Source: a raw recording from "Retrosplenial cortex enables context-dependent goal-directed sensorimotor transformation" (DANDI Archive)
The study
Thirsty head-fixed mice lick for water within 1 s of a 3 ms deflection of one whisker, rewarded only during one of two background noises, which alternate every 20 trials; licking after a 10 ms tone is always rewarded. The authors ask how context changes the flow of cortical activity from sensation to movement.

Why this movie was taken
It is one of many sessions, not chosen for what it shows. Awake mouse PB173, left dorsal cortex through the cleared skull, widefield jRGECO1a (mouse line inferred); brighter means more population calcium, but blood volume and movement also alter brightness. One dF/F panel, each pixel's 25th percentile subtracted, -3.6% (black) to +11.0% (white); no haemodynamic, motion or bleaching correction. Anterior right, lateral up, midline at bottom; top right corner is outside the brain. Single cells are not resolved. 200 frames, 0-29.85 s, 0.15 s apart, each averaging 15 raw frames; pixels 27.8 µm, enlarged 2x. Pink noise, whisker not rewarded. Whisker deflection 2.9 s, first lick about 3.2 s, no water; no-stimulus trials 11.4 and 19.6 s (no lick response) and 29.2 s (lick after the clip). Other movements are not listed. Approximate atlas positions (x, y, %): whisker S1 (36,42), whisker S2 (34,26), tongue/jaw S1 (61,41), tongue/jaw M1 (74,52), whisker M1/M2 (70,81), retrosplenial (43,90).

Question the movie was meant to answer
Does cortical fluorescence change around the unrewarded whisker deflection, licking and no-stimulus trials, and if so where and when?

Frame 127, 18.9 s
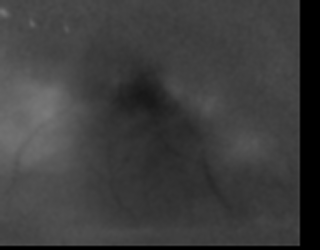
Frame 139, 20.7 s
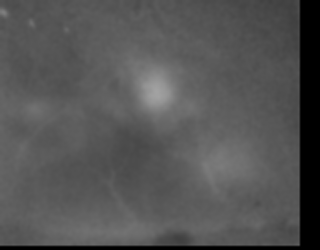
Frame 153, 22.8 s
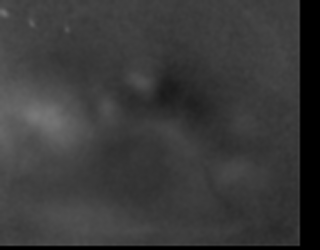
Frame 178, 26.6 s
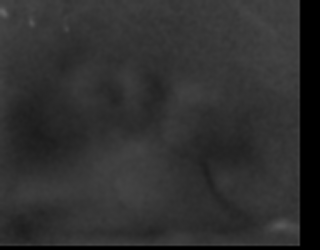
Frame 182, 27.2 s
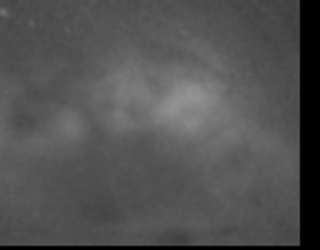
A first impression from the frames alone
Silences come in separate S1-frontal pairs arranged like a body map. Seen: at 23.9 s two separate dark patches, tongue/jaw S1 and the tongue/jaw M1 region, are divided by brighter tissue. At 28.1 s the frontal patch is more medial, matching the limb and whisker silence in S1. The frontal partner moves with the S1 site. Earlier notes report a mouth-pair correlation of about 0.9 after 18 s. Known: S1 and motor cortex are reciprocally connected. Inference: absence of activity may be routed through the same topographic links as sensory signals, so silences could map S1-M1 partners without stimulation. The gap between patches argues against simple spread across the sheet, and a shared blood change would have to be oddly matched.

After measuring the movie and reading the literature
Dark S1–frontal pairs follow the known map
When a spot of touch cortex goes dim, a matching spot in motor cortex sometimes dims with it, and on average the matching spot shifts with body part, but bright moments show the same pairing and this touch-to-motor map is already known.

The needed causal tests, movement regression and silencing one partner, could not be run here, and the event-by-event test came out weak: dark events showed the shift significantly in 2 of 4 evaluable movies, both from one mouse.

Even so, the described frames are real. At 23.85 s one dark patch lies at the tongue/jaw side of S1 and another just anterior-medial of tongue/jaw M1, with less dark tissue between; at 28.05-28.2 s, with whisker and limb S1 dark, the frontal minimum lies about 0.2 mm more medial. The troughs arise within one 0.15 s frame, too fast for blood volume.

Pairing is loose. Only 10 of 53 frames with a strong S1 trough late in the clip had a strong frontal trough, whisker S1 is deeply dark with little change at its partner in frames 171 and 192-193, and frames 194 and 196 go against the shift. Co-occurrence exceeds chance in 4 of 5 calcium movies.

On average the map is ordered. Moving an S1 seed from mouth to whisker territory moves its frontal partner 0.67-0.78 mm medially in 5 of 5 jRGECO1a movies from 4 mice. The slope alone does not beat its null, and PB177 fails after global regression. The single tdTomato movie lacks ordering with local contrast over all frames, but shows it in bright frames and after global regression, so geometry can imitate part of this result.

Silence is not special: the brightest frames choose similar partners (5 of 5), and the mouth correlation is 0.92 before and after 18 s. The gap argument fails for the mouth pair and for one whisker seed, and holds against control only at intermediate S1. The limb pair is unsupported.

Processing matters. "Dark" means below each pixel's own 25th percentile, not silence; clipping at -3.6% flattens frames 189-190; averaging 15 raw frames hides lags below 0.15 s; scattered light widens patches; the clip is 30 s of a long session, uncorrected for motion or blood. These could create the apparent synchrony and silence, and help the ordering, but not the fast paired dimming.

The best reading is the low phase of ordinary S1-frontal co-fluctuation. Its cause is untested. The source paper computes baseline seed correlations and its captions indicate maps for these areas. The nearest opened paper, PMC11469677, already shows a mirror-reflected S1-to-motor map with axons and optogenetics. What remains is that troughs follow a similar averaged map in four mice. A useful next test is trough- and peak-triggered maps from full sessions, with movement regressed out and several tdTomato mice.

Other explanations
These overlap with the description above, being candidate causes or alternatives. (1) Movement or its cessation dims S1 and motor areas of one body part together: fits zero lag and both signs; untestable without tracking; about 45% as a main cause. (2) Simple spread across the sheet or scattered light: not excluded for the mouth pair (dip 0.00-0.03, control 0.02) or the PB173b whisker seed; less likely for the x=44 seed, whose dip exceeds control in 5 of 5; about 12% overall. (3) Blood, motion, geometry or analysis: speed and 4-9 times smaller tdTomato local amplitude argue against, but tdTomato orders after global regression (-1.0) and in bright frames (-0.74), and n=1 control; about 8% for the ordering. (4) Silence-specific routing: not needed, since bright frames match; about 3%.

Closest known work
Nearest, PMC11469677 (opened by keyword): same laboratory and indicator; mirror-reflected S1-to-motor map in axons and optogenetically evoked wide-field responses, more lateral S1/S2 sites mapping to more anterior motor cortex. Same: ordered frontal partner. Differs: evoked, whisker-related S1/S2, lateral-to-anterior axis; here spontaneous, both signs, mainly anteroposterior S1 shift to mediolateral frontal shift. Left as new: only that troughs follow a similar averaged map.
PMC4909937 (opened): spontaneous GCaMP6 seed maps with separate motor islands for barrel and hindlimb seeds, and a travelling-seed montage; signs not separated in the passages read.
PMC5328594 (opened): barrel-motor spike-triggered maps matching axonal projections, with later prolonged depression.
PMC8285666 (opened): same laboratory; joint transient suppression of tongue/jaw S1 and M1 after whisker deflection; task-evoked, trial-averaged.
PMC6608481 (Vanni and Murphy 2014) and PMC3928052 (believed Mohajerani 2013, id from memory): tried, not in the open collection.

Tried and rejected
Fixed-box frontal minima often fell on the box edge near tongue/jaw S1; replaced by local-contrast minima. First seed maps with global regression had edge-bound frontal peaks, and that regression orders tdTomato, so they are not used as proof. Slope-based null was not significant in any movie. The seed line and frontal window were chosen by me after viewing maps, and neighbouring seeds are smoothed together; the shift null keeps this smoothness. Frames within a run are not independent, so event P values are optimistic. The tdTomato frontal peak r (0.50 or more) also exceeded its own null (0.42). No searches were left before co-activation-pattern papers could be examined. Not run: dark-only shift null, movement regression, 100 Hz lag analysis (raw frames not available here).

